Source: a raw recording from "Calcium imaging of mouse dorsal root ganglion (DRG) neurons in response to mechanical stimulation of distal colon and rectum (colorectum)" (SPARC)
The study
The authors image mouse dorsal root ganglia (DRG), kept alive ex vivo and still connected to the colorectum, to characterise how colorectal sensory neurons respond to mechanical and chemical stimuli and where they lie.

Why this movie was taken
It is one of many recordings across ganglia and mice, not chosen for what it shows. This is the T13 ganglion of mouse 20200901 (saline group). VGLUT2 sensory neurons express the calcium sensor GCaMP6f; widefield. Only a small share of a ganglion's neurons serve the colon. The file name indicates graded colorectal distension (15 to 60 mmHg); onset times are not recorded. Left: fluorescence as deposited, reduced in size. Right: the same field, aligned, showing each spot's rise over baseline relative to its surroundings (black none, white 5%), lightly smoothed in space and time. The right panel hides field-wide changes; focus shifts, movement or debris can light it up, and rings or crescents during shifts are probably dust. One frame in 7 of 1225 was kept (175 frames), so brief events can be missed. There are no time stamps (complete recordings last about 30 to 35 s); the scale is unknown.

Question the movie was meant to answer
Do any neurons in this ganglion change fluorescence during colorectal distension, and if so which, where and when?

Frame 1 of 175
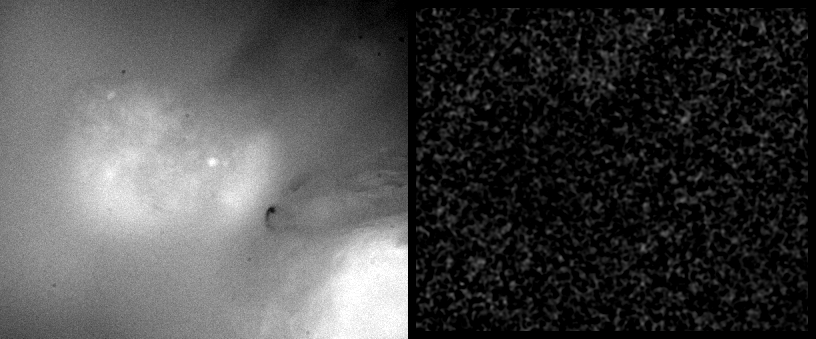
The T13 ganglion holds the cell bodies of sensory neurons whose peripheral axons run to body wall and viscera and whose central axons enter the spinal cord. Only a few of these neurons are likely to supply the colorectum, through the splanchnic pathway [PMC6288476]. When distension stretches the gut wall, mechanically gated channels in their endings depolarise the terminal and trigger spikes. Spikes reaching the soma open voltage-gated calcium channels, and GCaMP6f, expressed in the VGLUT2 neurons, brightens as it binds the incoming calcium. In lumbosacral ganglia prepared the same way, one spike usually adds more than 3% to a focused soma and the signal returns to baseline within one to two seconds [PMC6513768], so a stretch-sensitive cell should appear as a soma-sized rise that follows its firing.

At this point the ganglion looks quiet. It glows diffusely, probably from resting GCaMP6f, out-of-focus cells and autofluorescence, and most somata cannot be separated. One compact body near one end of the ganglion and a fainter one near the opposite margin stand out, but brightness alone could mean high sensor expression, raised resting calcium, an unhealthy cell or an autofluorescent particle. Neither shows a distinct rise over baseline; the change map holds only fine speckle, consistent with noise. Whether distension has begun is unknown.

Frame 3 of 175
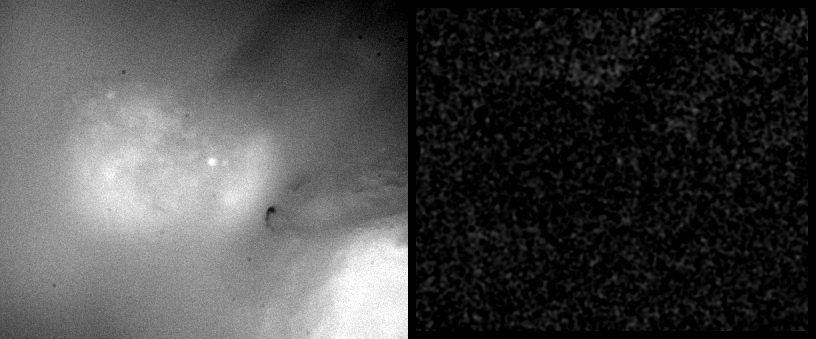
The ganglion stays quiet, with no neuron showing a calcium rise that stands clear of noise. The interval probably covers only about 0.4 s, if this recording has the usual length, so it samples a brief stretch of rest or of a stimulus too weak to recruit these cells.

The compact bright body and its dim neighbour hold steady, as does the fainter body at the opposite margin. Their brightness therefore reflects a standing level of fluorescence rather than a burst of firing under way now. A steady level cannot separate high resting calcium from strong sensor expression or autofluorescence.

The faint, broad haze in the change map lies mostly along and beyond the ganglion's edge and has no soma-like outline, so slight tissue movement or uneven background explains it better than spiking. Isolated spikes could still go unseen, because a single spike may add too little calcium to show above this diffuse glow.

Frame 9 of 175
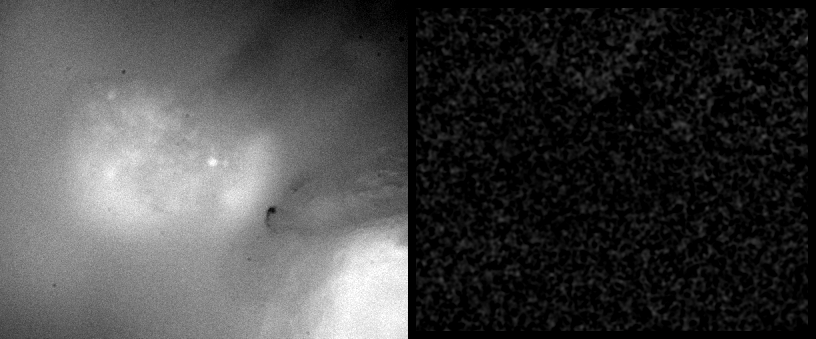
The ganglion's neurons remain at rest as far as this recording can show, but the tissue begins to be pulled. Around frames 8 to 9 the ganglion slides by a few percent of the bright body's width, while the dark specks stay put; the specks are probably dust, since they lie in the same places in another recording of this ganglion. That other recording shows a slide at the same point, so this is probably the gut tugging on its nerve as distension starts, although no pressure trace confirms it.

Over this interval, roughly a second, no soma builds up calcium above the noise. Strong, maintained firing in a well-focused, sensor-expressing cell is therefore unlikely; sparse spikes, or firing in deep or blurred cells, are not excluded. The compact bright body and its dim neighbour still show no calcium transient. A very faint patch persists at the ganglion's margin without growing or taking on a cell outline, and tissue movement across that steep brightness edge probably explains it better than a neuron responding to stretch.

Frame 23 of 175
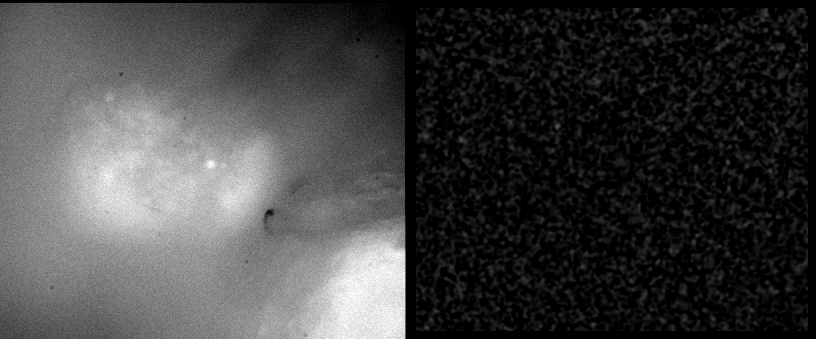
The ganglion is held slightly displaced, probably by a distended gut, yet its neurons stay almost silent. The small slide against the dark specks is complete by about frame 11 and then holds through the interval, roughly 2.5 s if the recording has the usual length. The compact bright body, its dim neighbour and the body at the opposite margin keep their standing fluorescence. A maintained volley from the gut should have built up visible calcium in a well-focused, sensor-expressing cell by now, so this stretch is either too weak to recruit such cells, or the colonic neurons are out of view or too blurred to detect.

From about frame 21, one small spot inside the ganglion, between the compact bright body and the body at the opposite margin, may be starting to rise; it is only just above the flicker. If it is a neuron, it begins some 2.5 s after the pull began, later than expected of a cell driven by the onset of stretch. The patch at the ganglion's margin fades without ever taking on a soma outline. In the last frame the ganglion, tissue and specks all jump together and blank edges appear, which is a shift of the whole image and not of the tissue.

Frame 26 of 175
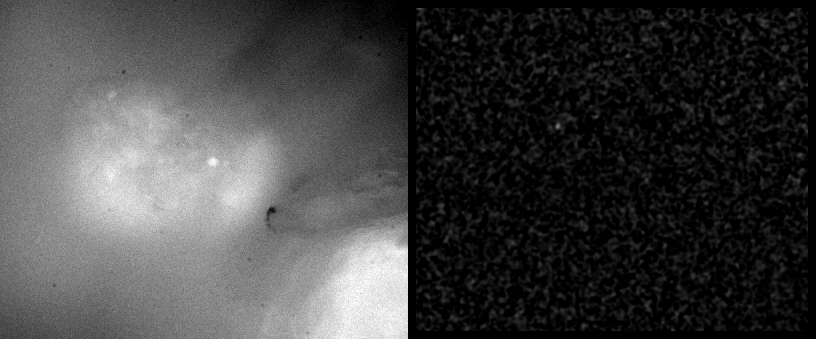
One small spot inside the ganglion, between the compact bright body and the body at the opposite margin, is probably a neuron loading calcium. It strengthens to about 2% over its surroundings in the unprocessed fluorescence and holds its place for about half a second, while the surrounding speckle changes from frame to frame. Its size is close to that of the bright body, as a soma's would be, but no distinct cell can be made out there.

If it is neuronal, a few spikes have let calcium into the soma, either from gut stretch or spontaneously. The whole image steps back into register at the start of the interval, but the spot was already rising and outlasts that single displaced frame. The bright body and dark specks, which should also light up if alignment failed, stay quiet. The tissue stays in its slightly pulled position, so the gut is probably still distended. The rest of the ganglion shows no response.

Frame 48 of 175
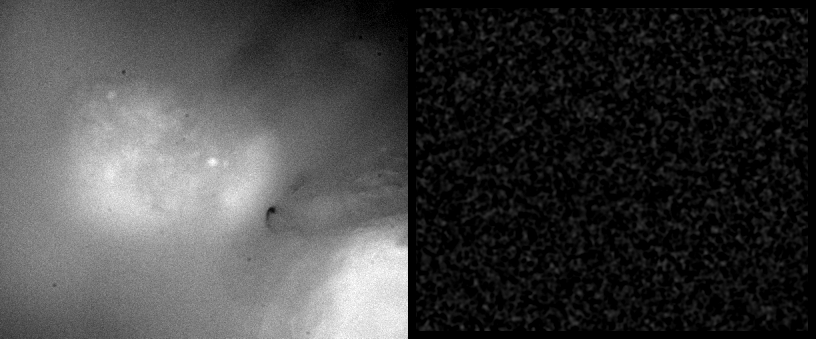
The candidate neuron finishes a calcium transient, and the tissue is released as it does so. Its spot dips near frames 27 to 28, climbs to about 3% over its surroundings near frames 30 to 33, then falls and is back at baseline by about frame 45. At about 0.2 s a frame it stays above half height for roughly 2.5 s. That course suits a soma that fired several spikes, stopped, and then cleared its calcium by pumping and buffering while GCaMP6f released its own.

The ganglion slides back against the dark specks over frames 31 to 34, probably as the gut is deflated, just as the spot peaks and starts to fall. Firing that ended with the stretch would look like this. A movement or focus artefact is less likely, because the spot grew while the tissue was held still. Around frame 41 the ganglion is pulled the same way again, and the candidate does not brighten by frame 48. A stretch-driven cell should probably have responded again, so spontaneous firing now looks at least as likely. The other visible bodies stay at their standing levels.

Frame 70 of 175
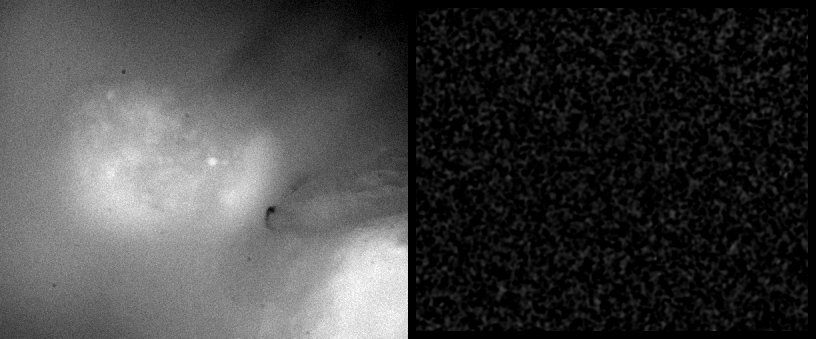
The ganglion's neurons stay quiet for roughly another 4 s, if the recording has the usual length, through most of a second pull and its release. The ganglion remains displaced against the dark specks until about frame 64 and slides back over frames 65 to 67. If each pull marks a distension, this one lasted about as long as the first, some 5 s.

No soma shows a calcium rise that keeps its place from one frame to the next, and the candidate neuron does not brighten again. Colorectal afferents that respond to low pressure also respond at every higher step in this kind of preparation [PMC6513768], so silence in the second pull weakens the case that the candidate is such a cell. The compact bright body, its dim neighbour and the body at the opposite margin show no calcium transient, so a strong response in a well-focused cell is unlikely. Weak, deep or blurred afferents could still be active unseen.

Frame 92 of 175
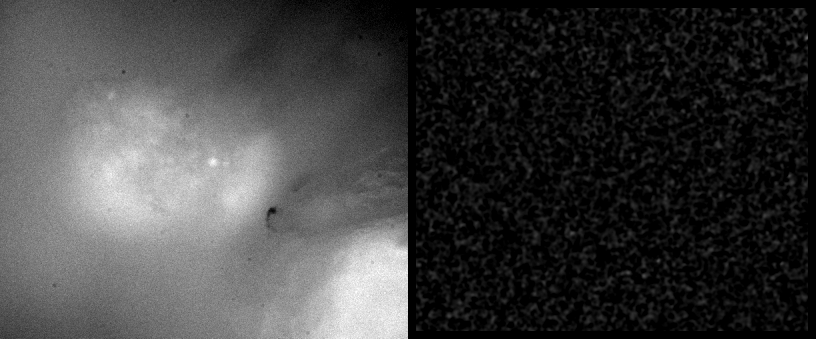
The ganglion is pulled a third time, and its neurons still stay quiet. At about frames 73 to 74 it slides against the dark specks once more, by roughly a tenth of the bright body's width, clearly further than in the two earlier pulls, and it is held there to the end of the interval. The larger slide would fit a higher pressure step, although no pressure trace is available.

Over roughly 4 s, if the recording has the usual length, no soma-sized calcium rise keeps its place between frames, and the candidate neuron shows no second transient. If its earlier rise was real firing, it has failed to recur under a stronger pull, which favours an isolated spontaneous burst over a graded stretch response. The compact bright body, its dim neighbour and the body at the opposite margin hold their standing fluorescence. This argues against strong, sustained firing in a well-focused, sensor-expressing cell; weak, deep or unlabelled colonic afferents could still be active unseen.

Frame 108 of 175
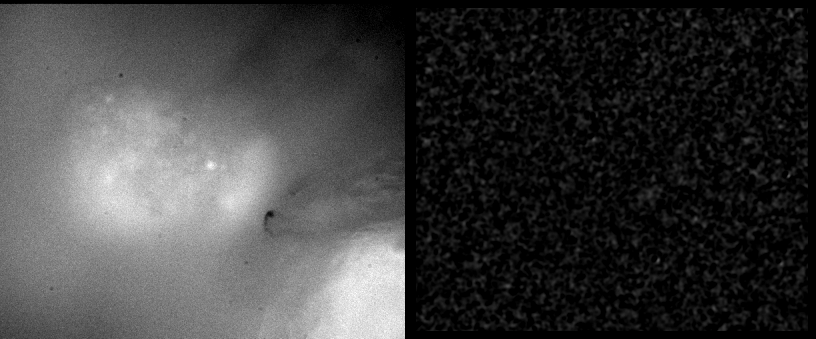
The ganglion is released near frames 97 to 98 and pulled again at frames 105 to 106, this time by about a sixth of the bright body's width, the largest slide so far. If these pulls mark distension, a stronger step has just begun. No soma answers its onset with a clear calcium rise.

In the lobe beside the compact bright body a very faint patch gathers from about frame 102 and is just visible by frame 106. It starts before the new pull, while the tissue is at rest, so stretch onset did not trigger it. A blurred neuron spiking spontaneously is possible; a slow focus change across this bright lobe is the main alternative. In frame 108 the whole image, specks included, jumps and blank edges open, but the patch was already there, so that jump did not make it.

The candidate neuron has now gone about 13 s without a visible repeat, if the recording has the usual length, and the compact bright body, its dim neighbour and the body at the opposite margin keep their standing fluorescence.

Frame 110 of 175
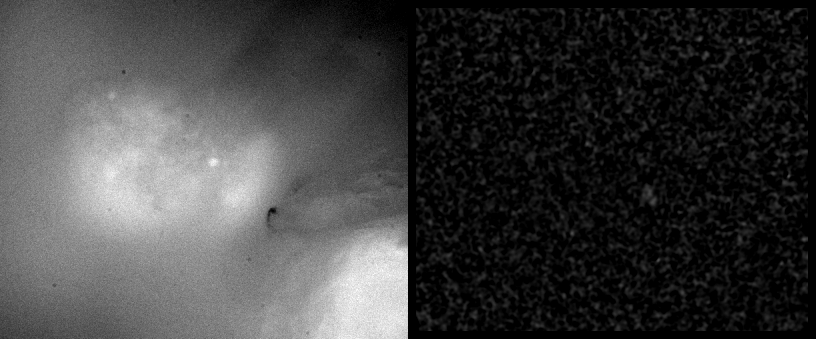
A neuron, or a tight group of them, in the lobe beside the compact bright body may be carrying a weak calcium load. Its patch persists for roughly another 0.4 s, if the recording has the usual length, and is at its clearest so far, yet it reaches only about 1 to 1.5% over its surroundings. It spreads about one and a half times as wide as the bright body, as a soma below the focal plane would look.

The image is back in register in both frames and the ganglion is still held in its pulled position, so neither a jump nor a fresh slide accompanies the patch. The bright body shows no matching change. Imperfect alignment is therefore a poor explanation; a slight focus change across this bright lobe is not excluded.

If the patch is neuronal, spikes are probably loading calcium into a blurred or deep soma. It lies apart from the earlier candidate, which stays silent, so this would be a different cell.

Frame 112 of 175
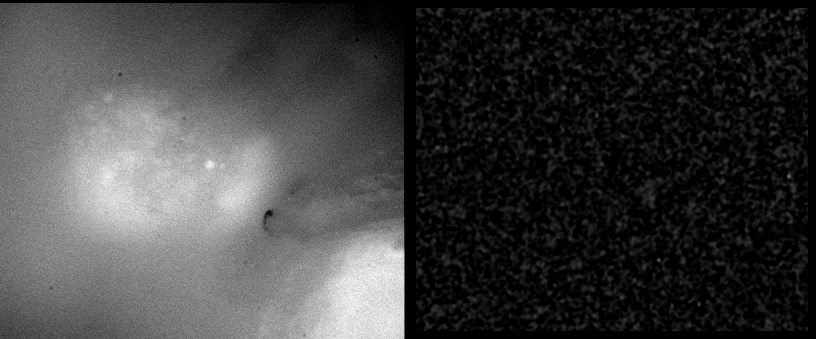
The possible neuron or tight group in the lobe beside the compact bright body holds its calcium without building it further. Its patch keeps its place for about 0.4 s, if the recording has the usual length; it looks a little more diffuse, but the change is within the flicker. If spikes loaded this cell, they have become sparse enough for pumping and buffering to keep pace.

The whole image is displaced in both frames, dark specks included, with blank edges, while the ganglion stays in its pulled position relative to the specks. The patch neither appeared nor vanished with this jump, so the jump is not its cause. A pull held this long should keep a slowly adapting stretch afferent firing, but the patch began before the pull and gains nothing from it. The bright body, its dim neighbour and the earlier candidate show no calcium rise, so nothing suggests a wider response to distension.

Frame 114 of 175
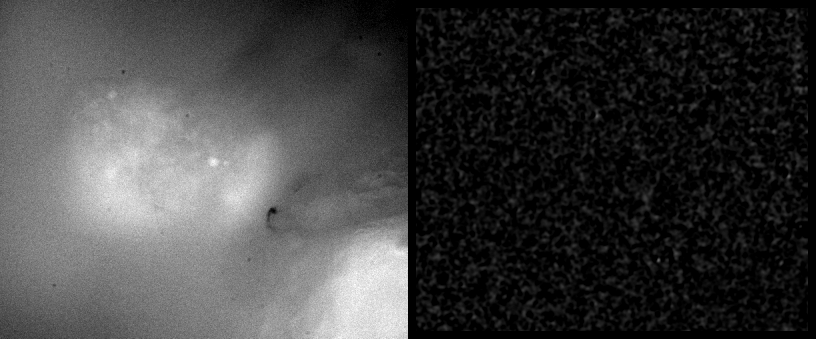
The possible neuron or tight group in the lobe beside the compact bright body shows no further calcium loading, but its signal is not yet gone. Over roughly 0.4 s, if the recording has the usual length, the patch looks thinner, while the unprocessed fluorescence there still stands about 1% above its surroundings. A soma that has slowed its firing and is clearing calcium would look like this, and so would a slow focus change.

The image steps back into register and the blank edges close, yet the patch persists. It has now outlasted two whole-image jumps and was present before either, so those jumps do not explain it. The ganglion is still held in its pulled position.

The earlier candidate, the bright body and its dim neighbour show no calcium rise, so there is still no sign of sustained stretch-driven firing.

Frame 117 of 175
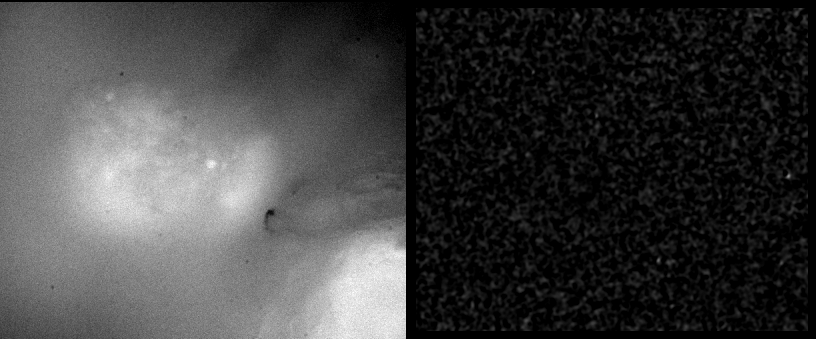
The possible neuron or tight group in the lobe beside the compact bright body clears most of its signal: over roughly 0.6 s, if the recording has the usual length, its patch sinks to about the level of the flicker. It has lasted some 2.5 to 3 s in all. The ganglion is still held in its pulled position, so if the patch was firing, the firing waned during the stretch. The earlier candidate, the bright body and its dim neighbour stay flat.

The whole image, dark specks included, is displaced again in all three frames. The patch fades regardless, which fits the view that these jumps neither make nor remove it.

Tiny points brighten outside the ganglion exactly where dark specks lie. They are dust edges showing up because the tissue has slid beneath them, not cells. Nothing here suggests sustained, stretch-driven firing.

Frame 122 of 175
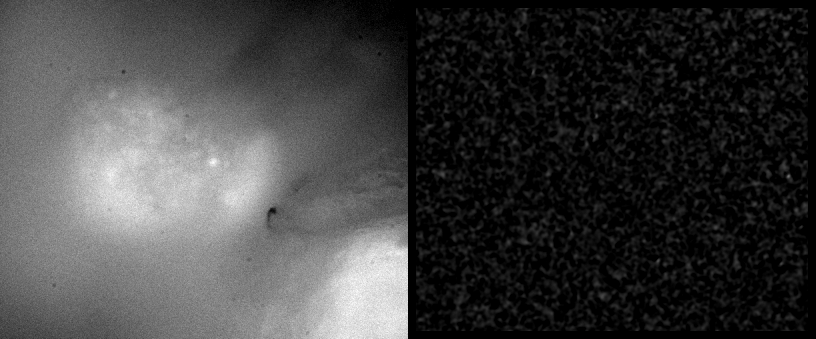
The ganglion's neurons are quiet again for roughly a second, if the recording has the usual length, although the ganglion is still held in its largest pull. The lobe beside the compact bright body returns to near its background level by about frame 120 and does not reload, either while the whole image is displaced or after it steps back into register at frame 119. Its patch therefore came and went within one held pull, starting before it, which is not how a cell encoding the stretch should behave.

By the end, the ganglion's interior between the bright body and the body at the opposite margin carries a very faint, diffuse haze, close to where the first candidate lay. It is barely above the speckle and has no soma outline, so I do not count it as a second transient unless it persists or grows. The bright body and its dim neighbour hold steady. Nothing here suggests a sustained afferent discharge, though sparse spikes or blurred cells could still escape detection.

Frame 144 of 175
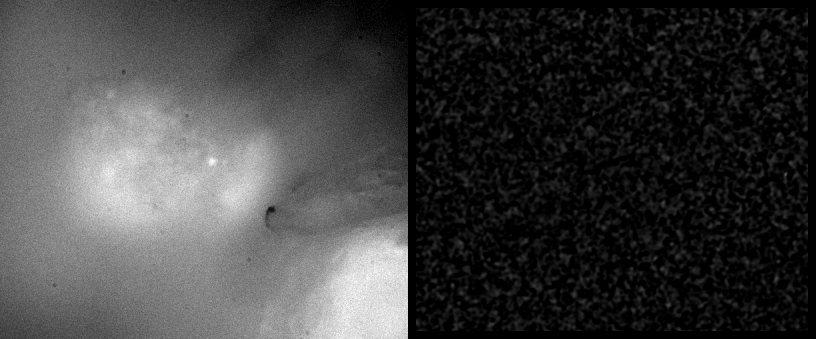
The ganglion is released from its largest pull, and no neuron responds to the release. Over frames 129 to 132 it slides back against the dark specks by about a sixth of the bright body's width, most of it within about 0.4 s. The pull had lasted about 24 frames, some 5 s if the recording has the usual length, like the earlier ones. Four pulls of similar length, at the same times as in another recording of this ganglion, are best explained by the four distension steps tugging on the attached nerve.

The faint haze near the first candidate is gone by frame 126, so it was most likely noise. That candidate does not reload, and the visible bodies keep their standing fluorescence. The lobe beside the bright body flickers just above the speckle near frames 138 and 142, too weakly to count.

The tiny points that recur outside the ganglion lie on the dark specks, so they are dust and not neurons.

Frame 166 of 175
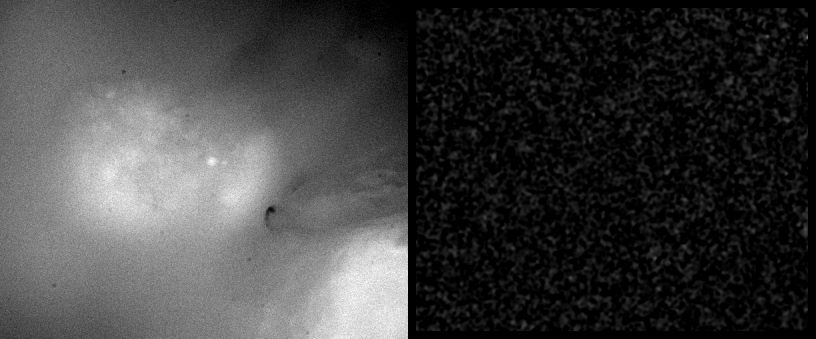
A neuron, or a tight group of them, in the lobe beside the compact bright body may fire briefly again. A patch of about 1.5 to 2% appears there by frame 146, peaks at frames 148 to 149 and sinks into the speckle by about frame 157. If the recording has the usual length, it rises within about 0.6 s and fades over about 1.5 to 2 s, as expected if a few spikes load calcium that the cell then clears.

The image is in register and the ganglion holds still against the dark specks throughout, so movement does not explain this patch. It comes more than 3 s after the last pull was released, when the gut is probably at rest, so stretch is an unlikely cause; spontaneous spiking fits better, and a slight focus change remains possible. The patch overlaps the one seen here earlier, though I cannot confirm that both come from one cell. The first candidate and the visible bodies stay flat, and the ganglion is quiet through frame 166.

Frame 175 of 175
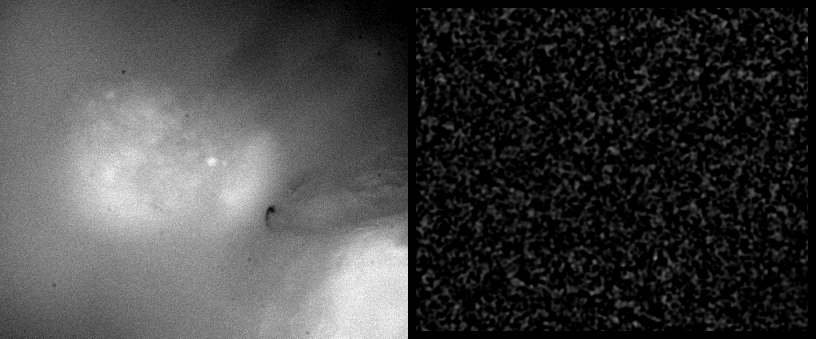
The ganglion's neurons end the recording quiet. Over roughly the last 1.7 s, if the recording has the usual length, no soma shows a calcium rise that keeps its place. Neither the first candidate nor the possible neuron or group in the lobe beside the compact bright body clearly reloads, and the visible bodies keep their standing fluorescence. The speckle strengthens in the last frame across ganglion and background alike, so it is noise, probably from less smoothing in time at the recording's end, rather than firing.

Across the movie, no visible neuron gives a strong or sustained response, and none follows the four pulls on the ganglion that probably mark distension. There are only brief, weak rises at two places: one late in the first pull that did not recur in the three later ones, and one in the lobe that rose twice, before the fourth pull and after its release. Sparse spiking is possible at both, most likely unrelated to stretch. This does not show that T13 lacks colonic afferents, since deep, blurred or weakly firing cells could be missed.

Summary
Sensory neurons in the T13 ganglion carry signals from body wall and viscera to the spinal cord. Stretch of the colorectum opens mechanically gated channels in the endings of the few neurons that supply it. Spikes reaching the soma admit calcium, and GCaMP6f brightens, then dims within a second or two as the cell clears it [PMC6513768].

Here the ganglion stayed mostly quiet while it was pulled four times. If the recording has the usual length, a frame is about 0.2 s. The ganglion slid against fixed dust specks over frames 9 to 31, 41 to 64, 74 to 97 and 106 to 129, each about 5 s; the first two slides were small, the third larger and the fourth largest, about a sixth of the bright body's width. Another recording of this ganglion shows the same timing, and the laboratory's published protocol uses 5 s steps at 15, 30, 45 and 60 mmHg [PMC6513768], so these pulls are probably the four distensions tugging on the attached nerve. One small spot inside the ganglion, probably a neuron, rose from about frame 21, peaked near 3% at frames 30 to 33 and was back by about frame 45 (about 4 to 9 s). In the lobe beside the compact bright body, a fainter patch of 1 to 2% came and went across frames 102 to 119 and again across frames 146 to 156. No visible neuron showed strong or sustained calcium loading.

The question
The movie answers this mostly in the negative. Two places changed weakly: the spot between the compact bright body and the body at the opposite margin (frames 21 to 44), and the lobe beside the bright body (frames 102 to 119 and 146 to 156). The first is the better candidate. It began some 2.5 s into the first pull and fell as that pull ended, but it did not return in the three later pulls. The lobe rose first just before the fourth pull and again more than 3 s after its release. Neither therefore follows the pulls as a stretch-coding neuron should. No pressure trace confirms that the pulls are distension, and the quiet does not show that T13 lacks colonic afferents: another recording of this ganglion, probably at another depth, shows several somata brightening more strongly, although those I traced do not follow the pulls either.

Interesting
1. The ganglion's own movement probably records the stimulus. Four pulls of equal length recur at the same times in a second recording of this ganglion, and dust artefacts in a recording from another mouse show similar timing. Confidence that they mark distension is high; that their size tracks pressure, moderate. Test: record pressure with the images, and repeat with the gut cannulated but not filled.

2. The first candidate stayed above half height for about 2.5 s and did not repeat. Low-threshold colorectal afferents respond at all four pressures and high-threshold ones only at the upper steps [PMC6513768], so a rise confined to the first step fits neither class. Confidence that it is neuronal is moderate; that it responds to stretch, low. Test: analyse every raw frame, repeat the distensions, and label colonic neurons by retrograde tracing.

3. The lobe brightened twice, about 8 s apart, with the tissue still during the second rise. One blurred cell or group could be spiking intermittently, since a cluster of bodies comes into focus close by in the other recording, although it did not brighten there. Confidence is low. Test: refocus on the lobe, record without distension, then block spikes with tetrodotoxin and lidocaine, since some of these neurons resist tetrodotoxin alone.

4. The compact bright body kept a steady, high fluorescence. It could be a strongly expressing neuron, a damaged cell with high calcium, or an autofluorescent particle. The steadiness is well supported; its cause is unknown. Test: depolarise with potassium, compare calcium-independent excitation, and stain for viability.

